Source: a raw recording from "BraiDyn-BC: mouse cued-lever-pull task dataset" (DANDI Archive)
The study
A collection of 25 water-restricted, head-fixed mice imaged over 15 sessions while learning to pull a lever with the right forelimb within 1 s of a tone and hold it for water. It was made to relate cortex-wide activity to movement and behavioural change.

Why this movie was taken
It is a one-minute excerpt from training day 11 of female VGluT1-Cre::Ai162 mouse VG1-GC#122, awake. GCaMP6s in excitatory neurons reports population calcium, not single cells, through the intact skull. Olfactory bulbs top, visual cortex bottom, left hemisphere left. Left panel: blue-excited fluorescence, fixed contrast. Right panel: blue minus violet dF/F (reduces blood-flow signals; some remain on vessels), against each pixel's 25th percentile in the clip, black -6.3%, white +38.8%. Each frame averages 9 raw frames (about 0.3 s), blurring faster events; 0-59.4 s; scale not recorded. Tones (0.2 s): 3.9, 24.0 s (successful pulls), 30.1 s (missed). Water: 4.1, 24.5 s. Pull bouts: 4.1-7.5, 9.6-9.7, 11.3-11.5, 14.0-14.8, 16.2-18.1, 20.0-20.6, 24.4-25.4, 31.7-32.0, 33.3-35.1, 38.0-38.2, 41.0-41.4, 45.1-45.4, 47.6-47.9, 51.1-51.4, 53.4-54.1, 56.9-57.7, 58.8 s. Lick contacts accompany many bouts; longest 4.4-7.2 and 24.6-28.7 s.

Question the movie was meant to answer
Does activity across the dorsal cortex change around tones, pulls, licks and water, and if so where and when?

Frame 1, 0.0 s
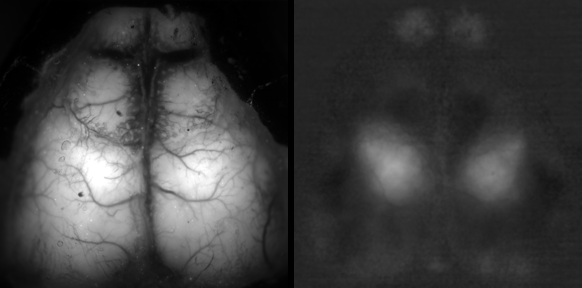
The excitatory neurons of the dorsal cortex are being watched through the intact skull of an awake, head-fixed mouse. VGluT1-Cre drives GCaMP6s in these cells, so the fluorescence reports pooled calcium from many cell bodies, dendrites and axons, weighted toward the superficial layers, and it outlasts the spiking that caused it. From other work, frontal motor areas help plan and drive forelimb and tongue movements, somatosensory areas receive touch and body-position signals through the thalamus, and the callosum couples the hemispheres. The right forelimb is represented mainly in the left cortex. By day 11 the mouse has practised linking tone, pull and water, and the question is which areas respond to each.

The cortex is already active before the first logged tone or pull. A patch in each hemisphere, probably limb and trunk somatosensory cortex with adjoining motor cortex, stands roughly 15-20% above its low-activity reference, and the left patch is somewhat stronger and reaches further anterolaterally. Frontal and visual cortex stay near reference, while the olfactory bulbs are modestly raised, perhaps with sniffing. The mouse is not still: a lick contact is logged here, and the load sensor averages 1.8 times the session mean over the first 2 s. Feedback from limb or postural movement is therefore a good candidate, though one frame cannot tell whether the activity is rising or decaying.

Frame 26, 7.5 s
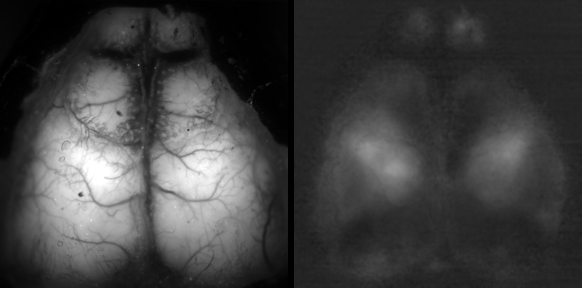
The cortex passes through several activity patterns rather than simply switching on with the tone. The paired limb and trunk patch halves within about 1 s, holds near 10%, and is gone by 3.0 s, after visual cortex has briefly risen on both sides at 2.4 s. By 3.6 s, apparently just before the tone, medial frontal cortex and a lateral patch in each hemisphere, probably whisker somatosensory cortex, are active, while limb cortex sits near or below reference. That timing argues against a tone response; it may be whisking, arousal or anticipation.

Around the start of the rewarded pull the rise is broad. From 4.2 to 4.5 s frontal, anterolateral and left limb cortex climb by roughly 5-15% from the level at the tone. This comes within 0.6 s of the tone, but pull, water and licking fall in the same window, so none can be credited alone. Medial frontal and lateral areas drop again by 5.1 s as the pull and licking continue.

Limb somatosensory cortex instead keeps climbing, to about 19% on the left and 11% on the right by 6.6 s, then broadens anterolaterally on both sides as the pull and licking end. Forelimb feedback, licking or posture could drive this; a similar left-heavy pattern accompanied licking and body movement at 0.0 s without a pull, so it is not specific to pulling.

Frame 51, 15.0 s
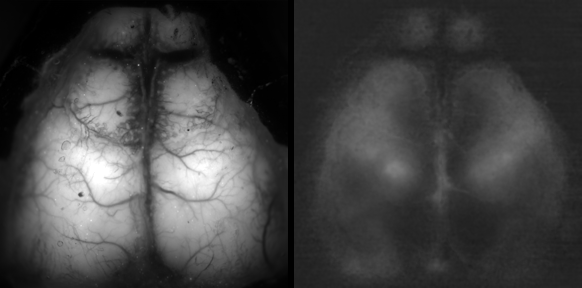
Visual and posterolateral cortex erupt in both hemispheres about half a second after the long pull and licking end. Visual cortex jumps from reference to over 30% between 7.8 and 8.1 s, about equally on the two sides, with lateral cortex joining at about 15% and frontal cortex barely rising. No tone or water is logged, so visual input, an eye movement, release-related arousal or a hypersynchronous discharge could each explain it. The signal has mostly cleared by 8.7 s, implying brief spiking. Limb and anterolateral cortex meanwhile sink, reaching the display floor on both sides by 9.3 s, through withdrawn drive, inhibition or residual blood-volume change.

Limb cortex then recovers around each brief pull. Compact paired patches, probably hindlimb or trunk cortex, appear near 11.4 s, which would fit postural adjustment.

At 13.2-13.5 s, over half a second before the next pull, medial frontal and lateral, probably whisker, cortex rise to about 10-20% with limb cortex low, the lateral patch about twice as strong on the left. This is a stronger version of 3.6 s and may be a recurring pre-pull state, although 8.7 s shows a weaker limb-frontal contrast. By 15.0 s, just after that pull, limb and anterolateral cortex have risen bilaterally, consistent with movement output and sensory feedback. The midline signal is probably residual blood flow.

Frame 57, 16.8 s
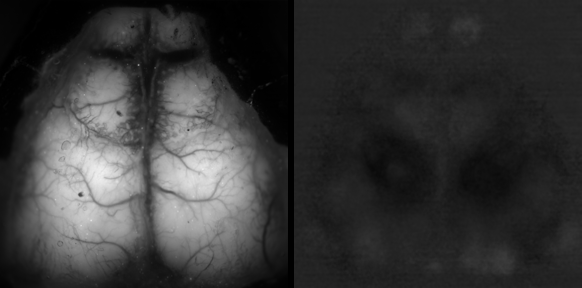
Limb and anterolateral frontal cortex stay active just after the pull, then switch off within about a second. Their bilateral band, brightest in left limb cortex, holds until 15.3 s, about half a second after release, and is nearly gone by 15.9 s. Because GCaMP6s clears slowly, spiking had probably fallen earlier.

Visual cortex falls separately, dropping well below reference on both sides by 15.9 s, before the next logged pull. It then rebounds, with a focal patch in right posterior, probably visual, cortex peaking near 16.5 s and fading by 16.8 s. With no stimulus logged, this one-sided event could be visual input or spontaneous activity.

The new pull begins near 16.2 s, yet limb cortex sinks below reference by 16.8 s, apart from a weak core in the left patch. Low limb activity is therefore not purely a pre-pull state, and pull onset does not reliably drive this area; holding may generate little feedback, or inhibition may suppress it.

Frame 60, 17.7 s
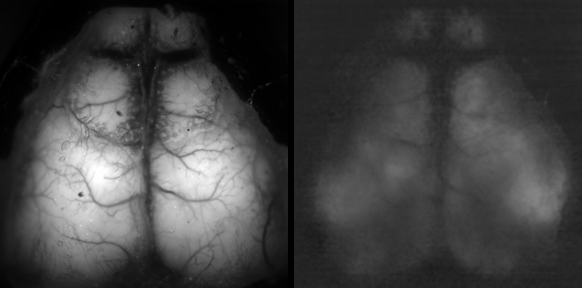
A sudden burst sweeps through frontal motor and lateral cortex, probably whisker and orofacial somatosensory areas, while the ongoing pull continues. Both hemispheres go from near reference at 16.8 s to above the display maximum (about 39%) in parts of frontal cortex by 17.1 s, with no resolvable spread. Limb cortex stays a relative hole at about 12%, and visual cortex and the olfactory bulbs join only weakly, so the burst is broad but area-specific.

Near-simultaneous onset suggests synchronous drive through thalamic or callosal circuits, or shared arousal. No tone, water or lick contact is logged, so whisking or a facial movement is plausible but licking is not supported. A hypersynchronous event is an alternative: such events in some GCaMP6 lines are bilateral and largest in anterolateral somatosensory, motor and frontal cortex, but were not seen in the VGluT1-driven Ai95 mice tested (PMC5604087), and one burst cannot decide.

The signal roughly halves by 17.4 s, implying that spiking was brief. By 17.7 s frontal cortex has largely decayed and lateral cortex lingers more strongly on the right. Left limb cortex holds near 11% while its surroundings fall, so a focus emerges there, possibly carrying right-forelimb feedback before release.

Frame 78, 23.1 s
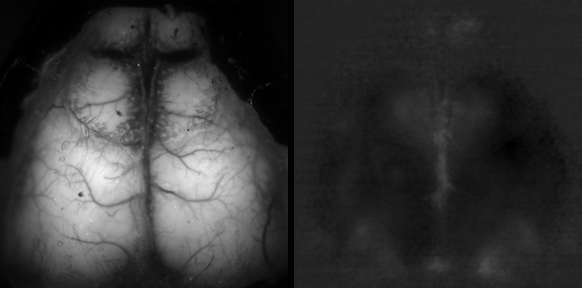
Visual cortex on both sides and right lateral cortex take over as the long pull ends, then limb and anterolateral cortex swing from deep suppression to paired activity around another uncued pull. Visual cortex jumps to over 10% by 18.0 s and peaks near 16% at 18.3 s, just after release, while right lateral cortex stays near 15% and left frontal and lateral areas fall. Reafference from release, an eye movement or a follow-on to the frontal-lateral burst could drive this. By 19.5 s limb and anterolateral areas are low on both sides, beyond the display floor in places and more extensively on the left, while medial frontal cortex is slightly raised. Inhibition or withdrawn drive could explain this, though residual blood-volume change may deepen it.

The next pull brings medial frontal, left lateral and right visual activity first, at 20.1 s with limb cortex still near reference; limb cortex joins at 20.4 s. The midline signal is probably vascular. Compact paired limb patches, probably hindlimb or trunk, dominate by 21.3 s, after release, stronger on the right, then broaden anterolaterally by 22.2 s. The right bias fits posture better than right-forelimb feedback alone. By 23.1 s they have faded and limb cortex is low again, almost a second before the tone, so this low phase cannot be a cue response.

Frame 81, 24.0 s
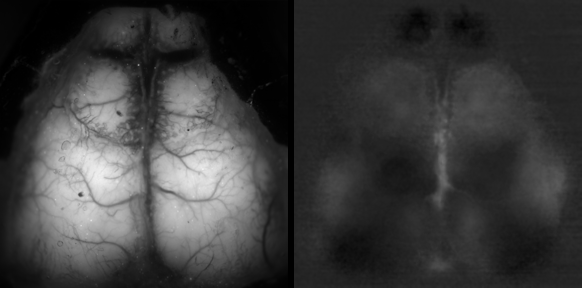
A second burst recruits frontal motor and lateral, probably whisker and orofacial, cortex, this time with no pull, tone or water logged. Both hemispheres go from near or below reference at 23.1 s to roughly 30% or more by 23.4 s, strongest on the right, again without resolvable spread. Limb cortex rises only modestly and visual cortex barely joins, so the pattern closely matches the burst at 17.1 s.

This recurrence shows the event does not need an ongoing pull. A stereotyped facial or whisking movement would fit, but so would a hypersynchronous discharge; sharp onset and repetition make the latter more credible without proving it.

The signal falls quickly by 23.7 s and is nearly gone at 24.0 s, implying that spiking was brief. Limb and posterolateral, probably visual, cortex and the olfactory bulbs then lie below reference, perhaps through inhibition or residual blood-volume change. The tone therefore arrives on a decaying burst, which would contaminate any measured response; none is apparent yet.

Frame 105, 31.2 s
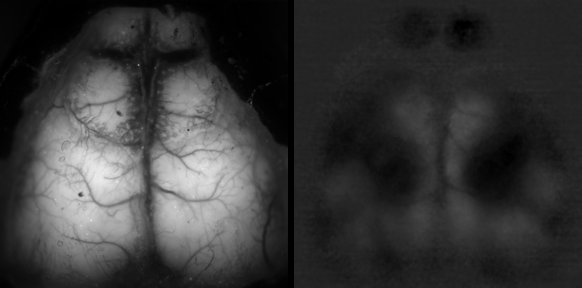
Limb somatosensory cortex and adjoining motor cortex take over during the rewarded pull and long lick bout, as in the first rewarded trial. By 25.2 s paired limb patches and visual cortex are active while medial frontal and lateral, probably whisker, areas fall. Limb activity peaks at 25.8 s, about half a second after release, near 18% on the left and 13% on the right, with the left patch reaching anterolaterally. It dips near 27.9 s and recovers on the left by 28.5 s. Forelimb, postural and licking feedback could each contribute; the pull alone cannot explain it. The olfactory bulbs rise too, probably with sniffing, and fall below reference after licking stops.

At 30.0 s, around the missed tone, left limb cortex is still active with a right lateral focus. Both successful tones instead met low limb cortex and raised frontal activity, so prior state may affect responding, though three trials cannot show this.

About half a second after that tone, at 30.6 s, paired medial frontal and lateral, probably whisker, foci rise from near reference to about 8%, without a pull. A delayed tone response or orienting movement is possible, but the same pattern arose without a tone at 3.6 and 13.5 s. By 31.2 s lateral activity has eased, limb cortex is deeply low on both sides and medial posterior cortex joins, half a second before the next pull.

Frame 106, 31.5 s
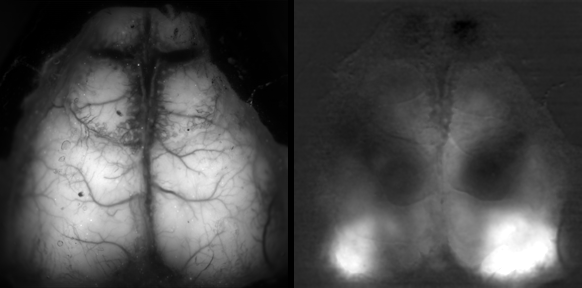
Visual cortex and perhaps neighbouring posterolateral areas fire a sudden burst in both hemispheres, the second such posterior burst after the one at 8.1 s and unlike the frontal-lateral bursts. Two posterior patches go from near reference to the display maximum (about 39%) within one frame, while limb cortex stays low on both sides and medial frontal cortex rises only modestly. The right patch is more than twice as extensive, whereas the first burst was nearly symmetric. No spread between areas can be resolved, so shared thalamic drive or callosal coupling could synchronise the two sides.

The burst comes about 1.4 s after the missed tone, too late for a simple auditory response, and around the start of the pull near 31.7 s and its lick contacts. The 8.1 s burst instead followed a pull and most pull onsets lacked one, so pull onset alone does not explain it. Unlogged visual input or an eye movement could. A hypersynchronous discharge is possible but less typical, because those described in other GCaMP6 lines favour anterolateral cortex and are infrequent or small in visual cortex (PMC5604087). Fine edges along vessels suggest slight brain movement, consistent with the mouse starting to move, but cannot account for patches this large and bright.

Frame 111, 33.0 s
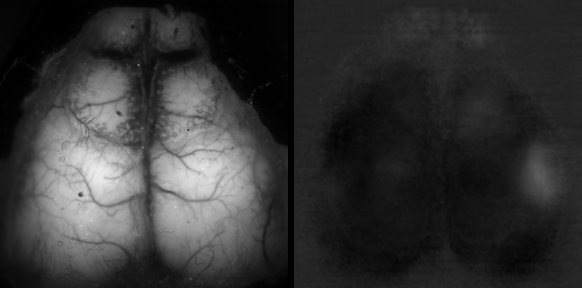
Visual cortex ends its burst while limb cortex joins the brief pull, and most of the dorsal cortex then goes quiet. Both posterior patches fade steadily and are nearly gone by 32.7 s, as expected if spiking was brief and calcium and GCaMP6s then cleared.

During the pull, frontal, lateral and left limb areas rise modestly by 31.8 s, while the right limb core lags. The left limb focus stands out at 32.1-32.4 s, just after release, consistent with right-forelimb feedback, though similar left-biased activity has occurred without a pull. The midline flash is probably vascular.

By 33.0 s most of the cortex is slightly below reference, through withdrawn drive, inhibition or residual blood-volume change. The olfactory bulbs rise slightly, perhaps with sniffing. A right lateral focus, probably whisker somatosensory cortex, grows from 32.7 s without a left counterpart, alongside a weak right frontal spot. Left-whisker input engaging connected whisker motor cortex could explain the pair, as could spontaneous activity. It precedes the next pull by about 0.3 s.

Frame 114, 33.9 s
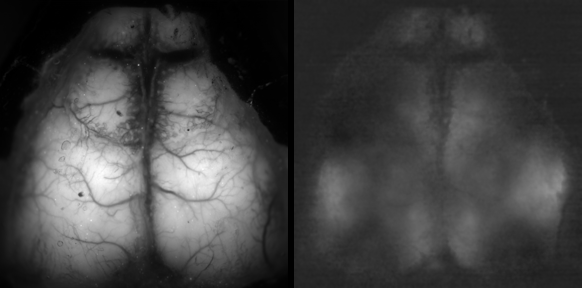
A third burst recruits probable whisker and orofacial somatosensory cortex with frontal motor cortex, around the start of the pull at 33.3 s. Both hemispheres jump from mostly below reference, with the right lateral and frontal cores exceeding the display maximum (about 39%). Limb cortex rises less, and posterolateral, probably visual, cortex stays low.

This time the burst has a visible precursor: the right lateral focus and weak frontal spot at 33.0 s sit where it becomes strongest. Activity may therefore have started in a right whisker-motor loop and recruited the left through the callosum, though whisking with stronger left-whisker input would also fit. The right bias argues against a simple right-forelimb command, and the stereotyped repeat keeps a hypersynchronous discharge plausible.

The signal drops sharply by 33.6 s, so spiking was probably brief. By 33.9 s, with the pull continuing, lateral patches linger while weaker medial frontal and medial posterior activity remains. The olfactory bulbs are modestly raised, perhaps with sniffing.

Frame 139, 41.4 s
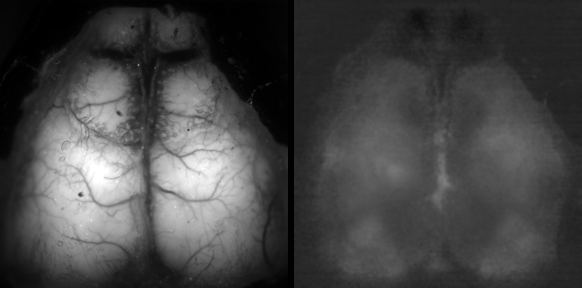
Frontal and probable whisker somatosensory cortex keep alternating with limb cortex through two further uncued pulls. At 35.1 s, as the long pull ends, a lateral patch and a frontal focus are active together, both stronger on the left; by 40.2 s the pair appears in both hemispheres. Since the similar pair at 33.0 s was on the right, frontal and lateral areas seem to co-vary within a hemisphere, as expected from known whisker sensory-motor connections, though whisking was not logged.

Visual cortex again swings from low at 35.1 s to compact paired patches at 36.3 s, while limb and lateral cortex sink below reference. Activity then builds stepwise with limb cortex still low: anterolateral frontal cortex joins at 36.6 s, and by 37.2-37.5 s medial frontal, lateral, retrosplenial and visual cortex stand near 10% on both sides. This lasts about a second and ends as the 38.0 s pull nears, so preparatory arousal or whisking could drive it, unlike the abrupt bursts.

Limb cortex is also below reference at 40.8 s, just before the second pull. It is active with anterolateral cortex after the first release, peaking near 15% at 38.7 s, and at 41.4 s with a left focus. Forelimb or postural feedback would fit. The olfactory bulbs peak at about 9% near 34.5 and 39.3 s, during or after limb activity, perhaps with sniffing. The midline signal at 41.4 s is probably vascular.

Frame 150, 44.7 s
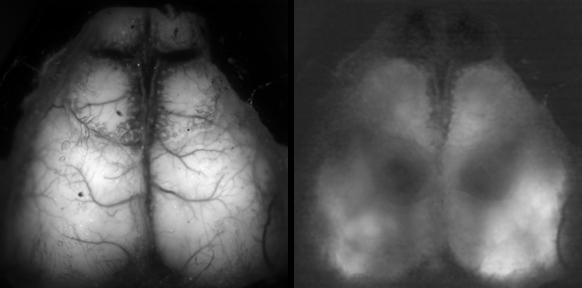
Visual and posterolateral cortex build to a third strong posterior burst, again larger on the right, after limb activity has switched off and frontal cortex has flared. Just after release, limb and anterolateral cortex are still weakly active at 42.0 s, the latter more on the right, but by 42.6 s limb areas are below reference and only small paired visual patches remain.

A left lateral, probably whisker, focus then appears with a weak left frontal spot (43.2-43.5 s), mirroring the right-sided pair at 33.0 s. At 43.8 s both hemispheres join: medial frontal cortex jumps from about 3% to 16% and lateral cortex reaches about 11%, with limb cortex low and medial posterior, probably retrosplenial, cortex raised. A one-sided pair has thus twice preceded bilateral activity, which fits recruitment through the callosum, though whisking on both sides would look similar.

This frontal activity fades to about 4% by 44.4 s as posterior cortex climbs, first on the right. By 44.7 s visual cortex stands near 20%, with a right core of about 30%, frontal cortex has risen again to 16% and limb cortex is a relative hole. With no tone logged and the next pull 0.4 s away, a tone is not required for such bursts. Arousal or visual input before movement could drive this one, as could hypersynchrony.

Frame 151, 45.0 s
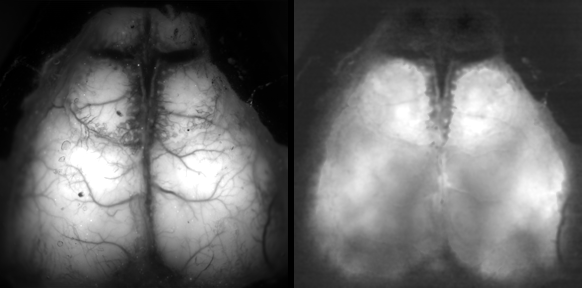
Excitation moves forward: as the posterior burst fades, frontal motor and lateral, probably whisker and orofacial, cortex erupt in both hemispheres around the start of the pull at 45.1 s. Medial frontal cortex goes from about 16% to 36%, with paired cores at the display maximum (about 39%), while posterior visual cortex falls from about 20% to 12%, most clearly on the right. Limb cortex rises from a few per cent to roughly 25%, its largest burst-time rise so far, but remains a relative hole, and the olfactory bulbs stay near reference.

This fourth frontal-lateral burst is the first to follow directly on a large posterior one. Its strongest frontal cores sit where activity was already building at 44.7 s, so frontal drive began rising before the logged pull and cannot simply be its sensory consequence. Posterior-to-frontal recruitment through cortical connections or thalamus is possible, but so are two overlapping events, such as arousal followed by facial movement and pulling. Coincidence with another pull onset, as near 33.3 s, hints at movement, yet the uncued 23.4 s burst lacked a pull, so hypersynchrony remains possible. The midline brightening is probably vascular.

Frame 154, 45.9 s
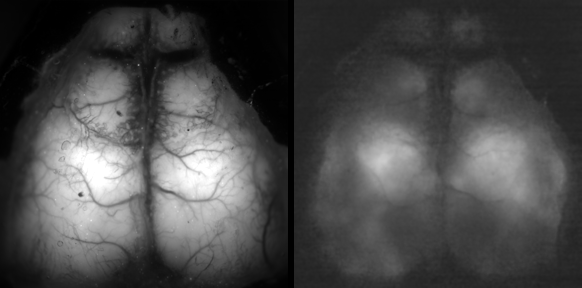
Limb somatosensory cortex takes over as the frontal-lateral burst collapses during the brief pull. By 45.3 s frontal, lateral and limb areas have dropped to a nearly even level of about 20% across both hemispheres, so the burst's spiking was again probably brief. Limb patches then emerge by 45.6 s, just after release, rising slightly to 22-24% on both sides while surrounding cortex decays, and they dominate at 45.9 s. The renewed rise, though small, suggests that limb neurons are freshly active rather than simply holding leftover calcium.

Both patches peak alike at 45.6 s; by 45.9 s the left has the brighter, more compact core and the right is broader. Right-forelimb feedback could contribute to the left core, but the strong right patch means that posture or other limbs probably contribute too. After the pull-free 23.4 s burst, limb cortex instead fell below reference, which favours movement and release over an automatic sequel to the burst. The long pull after the 33.3 s burst brought only a weak limb signal, however, so a pull alone does not guarantee it.

Small medial frontal foci linger on both sides, visual cortex falls to a few per cent, and the olfactory bulbs rise slightly, perhaps with sniffing.

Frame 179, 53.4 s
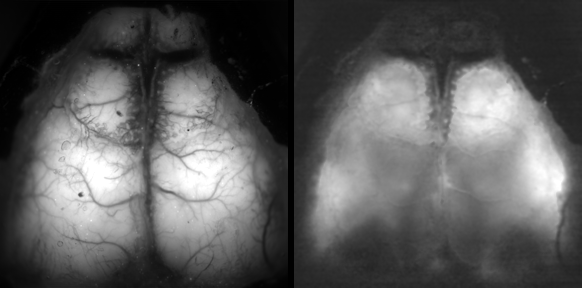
A fifth frontal-lateral burst recruits frontal motor and probable whisker and orofacial cortex in both hemispheres, beginning before the pull logged near 53.4 s. Frontal and lateral areas are already at 15-20% in the 0.3 s before the pull and peak as it starts, so this activity cannot be caused by pull feedback and may reflect preparation, arousal or whisking. The right side is stronger, nearing the display maximum laterally, while limb cortex reaches 16-18% and visual cortex stays low. Three of five bursts now peak around a pull onset, but pulls are so frequent that about one such coincidence is expected by chance, so the link is only suggestive. The repeated right bias argues against a simple right-forelimb command, and hypersynchrony remains possible.

Beforehand, the cortex runs through familiar states at lower amplitude. After the 45.9 s limb activity, most areas are below reference by 47.1 s. Limb and anterolateral cortex reach about 10% at 48.3 s, after the next release, and paired probable visual patches follow at 49.8 s.

Medial frontal cortex then rises to 13-14% and lateral cortex to about 10% at 50.4-50.7 s, with limb cores low, and eases by 51.0 s, just before another pull, again fitting the recurring pre-pull state. Limb cortex reaches about 8% just after release and is quiet by 52.2 s, so any feedback response is brief.

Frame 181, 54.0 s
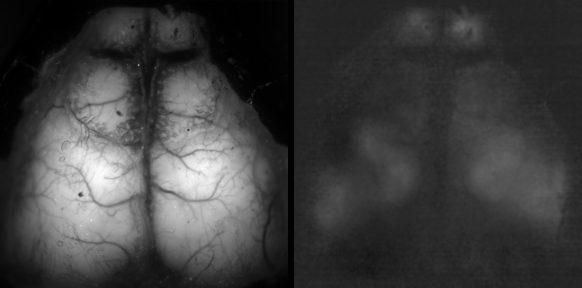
The frontal-lateral burst collapses during the pull, and limb somatosensory cortex outlasts it. By 53.7 s, with the pull continuing, frontal cortex has fallen from over 30% to roughly 12-16% and the right lateral, probably whisker, core is strongest at about 19%. By 54.0 s, around release, frontal cortex is near reference. Limb patches fade more slowly, from 16-18% to 7% on the left and 10% on the right, and so stand out, with weaker lateral activity. Unlike after the burst at 45.0 s, the limb signal never rises again. Some limb neurons probably kept firing with the pull while drive to frontal cortex ended, but slower calcium clearance there could contribute.

The left patch extends anterolaterally, as right-forelimb feedback might produce, but the right is at least as strong and broader, pointing to posture or both forelimbs.

The olfactory bulbs rise from near reference, more on the right, probably as sniffing drives mitral and tufted cells. Similar rises after the bursts at 33.3 and 45.0 s suggest a linked orofacial or arousal sequence.

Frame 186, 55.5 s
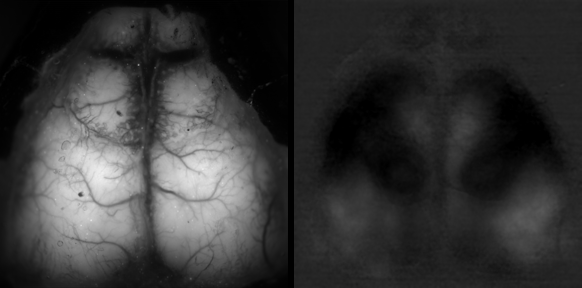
Most of the dorsal cortex shuts down after the pull, then activity restarts in posterior and medial frontal areas while limb cortex stays silent. The limb patches narrow to compact cores by 54.3 s, about 0.2 s after release, and are nearly gone by 54.6-54.9 s, so limb firing or feedback probably ended around release. By then frontal and lateral areas have sunk to or past the display floor on both sides. Inhibition or withdrawn drive after the burst would explain this, with residual blood-volume change possibly deepening it; similar deep lows followed the bursts at 8.1 and 17.1 s.

The olfactory bulbs stay raised through this silence and return to reference only by 55.5 s, so their drive, probably sniffing, is partly separate from cortical state.

A right posterior, probably visual, focus appears first at 55.2 s with a weaker left partner. By 55.5 s both sides broaden laterally to roughly 5-8%, and paired medial frontal cortex climbs from about 4% below reference to just above it. This resembles a weak version of the earlier limb-low pre-pull states, but the next pull is 1.4 s away, so it is not tightly locked to pulling.

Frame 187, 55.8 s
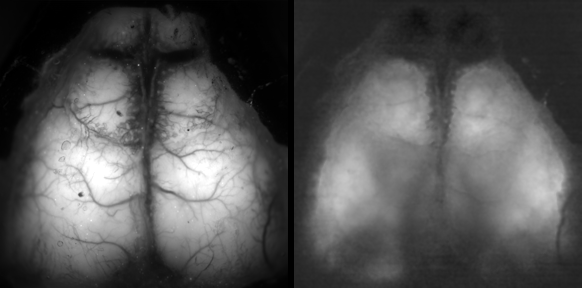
A sixth frontal-lateral burst recruits frontal motor and probable whisker and orofacial cortex in both hemispheres, with no pull, tone or lick contact under way. Anterolateral neurons that were near or at the display floor at 55.5 s reach roughly 20% within one frame, and the frontal and lateral cores approach 30%, almost equally on the two sides. Limb cortex also rises, to about 15-18%, but remains a relative hole; visual cortex stays mostly low and the olfactory bulbs dip below reference.

The frontal cores lie close to the weak medial frontal foci of 55.5 s, and the lateral cores partly overlap the earlier posterolateral patches, so these sites may have seeded the burst. Its launch from deep suppression suggests rebound excitability, though shared thalamic or arousal drive would also fit.

This is the second burst without a pull, which weakens the link to pull onset. Both preceded a pull by about 1 s, so preparatory arousal or facial movement is possible, but pulls are frequent and hypersynchrony remains plausible.

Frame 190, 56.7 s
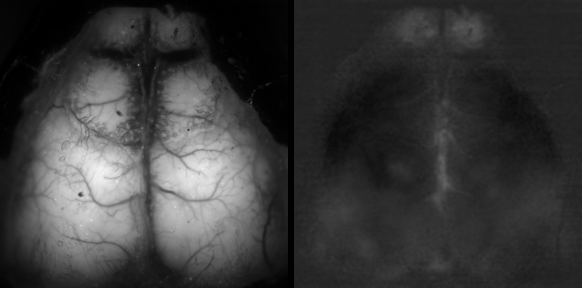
Excitatory firing in frontal and lateral cortex stops and gives way to a quiet phase just before the next pull. The burst holds at a lower, more even level of about 20% at 56.1 s, falls below 10% by 56.4 s, and by 56.7 s anterolateral cortex lies a few per cent below reference on both sides, a much shallower low than the one at 54.9 s. Inhibition or withdrawn drive after the burst would explain this, with residual blood-volume change possibly contributing; the bright midline is probably vascular.

Limb cortex does not take over. It falls together with the burst and only a faint left focus remains, much as limb activity failed after the pull-free 23.4 s burst, which supports linking the limb re-activation after the 45.0 s burst to movement.

The olfactory bulbs rise as cortex falls, right first, probably with sniffing. A pull is therefore not needed for this rise, although it was absent after the 23.4 s burst.

Medial frontal cortex is at reference only 0.2 s before the pull, so the proposed medial-frontal-high pre-pull state is not obligatory at this interval.

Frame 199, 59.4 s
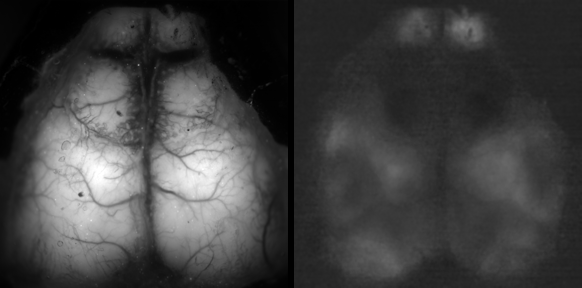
Limb somatosensory cortex takes over during the pull that begins near 56.9 s. As anterolateral cortex recovers from its low, compact limb cores emerge by 57.0 s and broaden to roughly 12-13% by 57.6 s, with the left patch reaching anterolaterally, as right-forelimb feedback might produce. The right patch rises almost equally, so posture or both limbs probably contribute. Paired visual patches grow alongside, then weaken by 58.2 s.

Limb activity outlasts release. The left patch shrinks towards a core while the right stays broad and spreads posterolaterally, and a separate left lateral, possibly orofacial, focus persists. The olfactory bulbs strengthen by 59.4 s, mainly on the right, perhaps with sniffing. The load sensor averages nearly twice the session mean from 58 s, so continuing body movement probably sustains the limb signal between pulls.

Neither pull brings a frontal-lateral burst, so pulling does not require one. Limb cortex is already active before the 58.8 s pull, so low limb activity is not obligatory beforehand either. The midline signal flashes around both pulls, along the sagittal sinus, while the brain hardly shifts within the image. A fast blood-volume change in that vein therefore remains more likely than sideways brain movement.

